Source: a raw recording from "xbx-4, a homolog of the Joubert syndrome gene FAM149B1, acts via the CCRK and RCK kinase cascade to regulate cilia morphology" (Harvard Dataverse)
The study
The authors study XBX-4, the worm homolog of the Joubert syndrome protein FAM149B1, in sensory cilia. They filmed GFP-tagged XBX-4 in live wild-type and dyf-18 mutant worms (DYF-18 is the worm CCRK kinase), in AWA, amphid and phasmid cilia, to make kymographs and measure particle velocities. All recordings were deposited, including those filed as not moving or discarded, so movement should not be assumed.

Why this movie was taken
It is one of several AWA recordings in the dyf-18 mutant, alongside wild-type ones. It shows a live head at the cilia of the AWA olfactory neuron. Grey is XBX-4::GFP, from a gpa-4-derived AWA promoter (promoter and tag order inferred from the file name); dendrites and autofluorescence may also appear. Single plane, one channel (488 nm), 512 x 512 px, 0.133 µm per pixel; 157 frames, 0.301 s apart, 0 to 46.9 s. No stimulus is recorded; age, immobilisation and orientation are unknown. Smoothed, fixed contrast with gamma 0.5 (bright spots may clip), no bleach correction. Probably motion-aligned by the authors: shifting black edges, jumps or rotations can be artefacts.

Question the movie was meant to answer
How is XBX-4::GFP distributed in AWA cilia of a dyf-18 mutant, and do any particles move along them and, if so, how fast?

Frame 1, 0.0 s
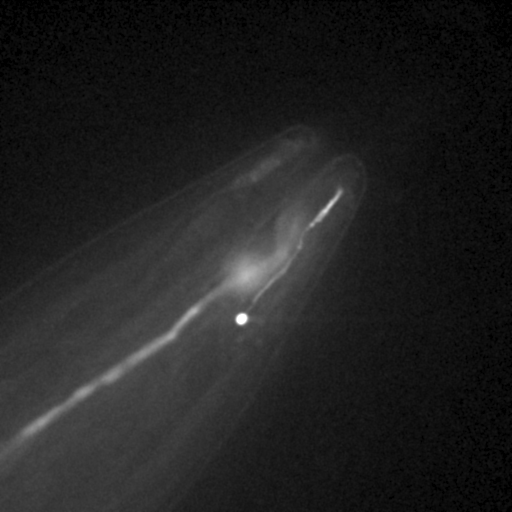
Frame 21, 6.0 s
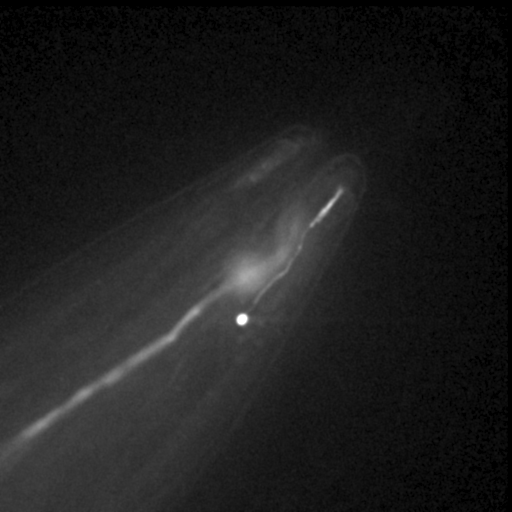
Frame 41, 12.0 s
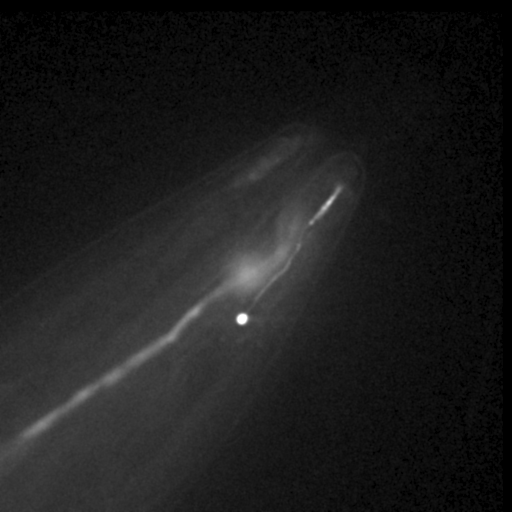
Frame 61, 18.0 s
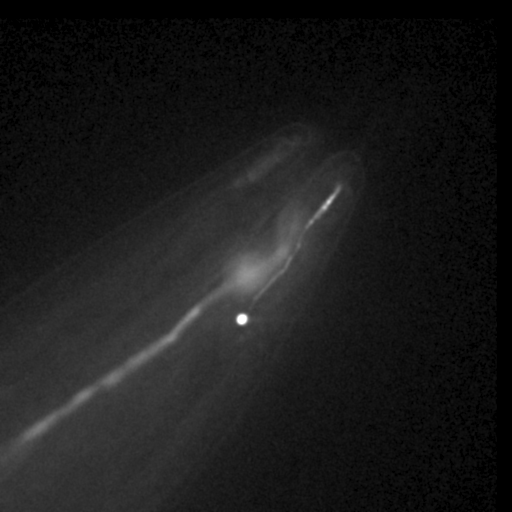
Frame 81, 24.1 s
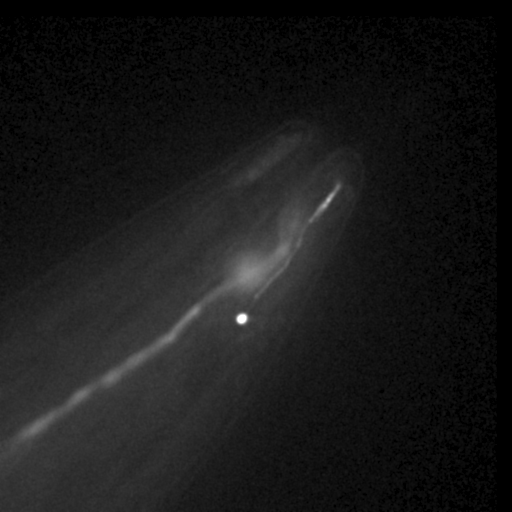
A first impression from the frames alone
XBX-4 traffic is visibly one-way, always away from the nose. Frames: about ten runs leave the rear edge of the pool and go away from the nose, against one marginal candidate toward it, yet the pool keeps its place and outline until the late focus shift. Established: IFT cycles cargo both ways. Inference: XBX-4 may be concentrated on trains in one direction and arrive by diffusion or in faint, dispersed loads, or the pool may be fed through an unseen limb beyond a bend at the nose. A large store drained slowly is also possible. Faint opposite traffic could be missed.

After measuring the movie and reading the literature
Cilium traffic mostly outward, past a probable bend
In this worm sensory cilium the labelled protein moves mostly away from the nose, and two sister recordings suggest, without proving it here, that the cilium folds back at the nose so that this is ordinary base-to-tip traffic, with return traffic that is faster and harder to see.

Whether this cilium's traffic runs outward or inward cannot be settled from this movie: one plane, one colour, and the limb that would feed the nose-end pool is out of focus. What can be counted is direction in the image. Behind the pool, 10 runs go away from the nose and 2 toward it (5 and 1 at the stricter threshold); further back it is 6 and 4 (5 and 1), and some weak toward candidates there move at 2.2-2.8 um/s. Near the pool, filtered power is four to six times greater away at 1.1-1.9 um/s, but not at slow speeds, and the imbalance fades rearward. Time reversal flips it. Injected toward runs at 1.5 um/s are recovered well at full brightness, those at 2.7 um/s less than half the time. So traffic is mostly, not always, away.

The first reader found this puzzling because a pool at the nose should need supply. Sister recordings offer an ordinary answer. In dyf-18_002 a process starts beside the dendrite ending, reaches a bright nose-end blob and runs back rearward. Outward power is about nine times the reverse on both limbs next to the blob, falling to 2.1 far out; speed rises from 0.7 to 1.7 um/s. The blob is clipped, so no run is followed through it. dyf-18_026 has a smaller hairpin with outward, accelerating flow. That is 2 of 3 other dyf-18 movies; the third could not be registered. One of two wild-type stalks is weakly outward, the other shows nothing, and four thin branches or processes show no direction.

In the main movie speed rises from 1.4 to 2.2 um/s away from the pool, as expected in the outer part of an outward path; gradual anterograde acceleration at a kinesin handover is known. I hold anterograde traffic in a bent cilium at about 0.7. Against it, 2.2 um/s exceeds the outward 1.7 of 002 and nears its inward 2.3-3.2. Motors, base and feeding limb are untested; retrograde flow from a true tip stays at about 0.2.

Return traffic exists in 002: five detections, some bright, against a strong loading bias. Single-plane imaging could hide limbs, and three-frame averaging in 002 penalises fast inward runs; neither creates one-way slopes. The pool is not shown to be constant or drained: its loss, to 0.45, matches dendrite (0.50) and background (0.47) bleaching.

The source paper could not be opened; its record lists AWA kymographs and velocities. What may be new is small: a known speed-up pattern seen with XBX-4 along bent dyf-18 cilia.

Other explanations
1. Retrograde-loaded XBX-4 leaving a distal tip at the nose: about 0.2. For: direction in the image; peak speed between outward and inward values of 002; no visible feeding limb. Against: dominant flow is outward in the 3 movies where a base could be assigned, and near-pool speeds of 1.4-1.9 um/s are below the inward runs of 002.
2. The process belongs to the other AWA, with its base at the bright spot (overlaps rival 1). For: it points at the spot. Against: no dendrite appears there through the focus shift. If it is the other AWA with an unseen base, the hairpin can still hold.
3. Pool draining: not measurable; its loss equals bleaching.
4. Artefact, below 0.05. Single-plane view can hide limbs and overlay strands, so it could mislead about polarity. The velocity filter and temporal high-pass suppress slow or stationary signal in both directions. Fixed 8-bit contrast and smoothing can lose faint runs. In 002 three-frame averaging smears fast inward runs more than slow outward ones, inflating its ratio. None makes sloped streaks in one direction; time reversal flips the result.
5. No inward XBX-4: contradicted in 002 by five detections; in the main movie weak candidates remain and sensitivity is low.

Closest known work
Nearest opened: PMC11043347 (in part): kinesin-II to OSM-3 handover zone with gradual anterograde acceleration in C. elegans chemosensory cilia. Same slow-to-fast pattern; not AWA, XBX-4 or dyf-18. Left as possibly new: the same pattern for XBX-4 along bent dyf-18 AWA cilia, in 2 movies.
- PMC9391949 (opened in part): dyf-18/dyf-5 loss elongates cilia and DYF-18 acts on AWA architecture; no XBX-4 traffic.
- PMC11217292 (opened in part): two-kinesin relay and outward microtubule plus ends; other cargo.
- PMC8500422 (opened in part): CCRK loss in human cells enriches IFT components at tips; possible parallel for weak return traffic.
- PMC11593760 (opened in part): AWA IFT analysed only in the proximal stalk.
- PMC8789290 (not opened; abstract): ARMC2 and RSP3 on anterograde trains in Chlamydomonas.
- PMC8692433 (could not be opened): same protein, cell and mutant.

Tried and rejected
Time reversal: flips. Shuffled null and injection. Pool drain: bleaching. Inside the pool: no direction, r 0.08 outward against 0.10 inward. No direction (forward/reverse variance): wt_045 0.91, 1.01, 1.09; 026 thin processes 1.04, 1.01; wt_046 branches 1.09, 1.08; 040 1.12, 1.24 but registration failed. The wt_046 stalk is weak, r 0.26 to 0.11. No dendrite at the bright spot during the focus shift. Ten searches: no open paper found on XBX-4 direction.

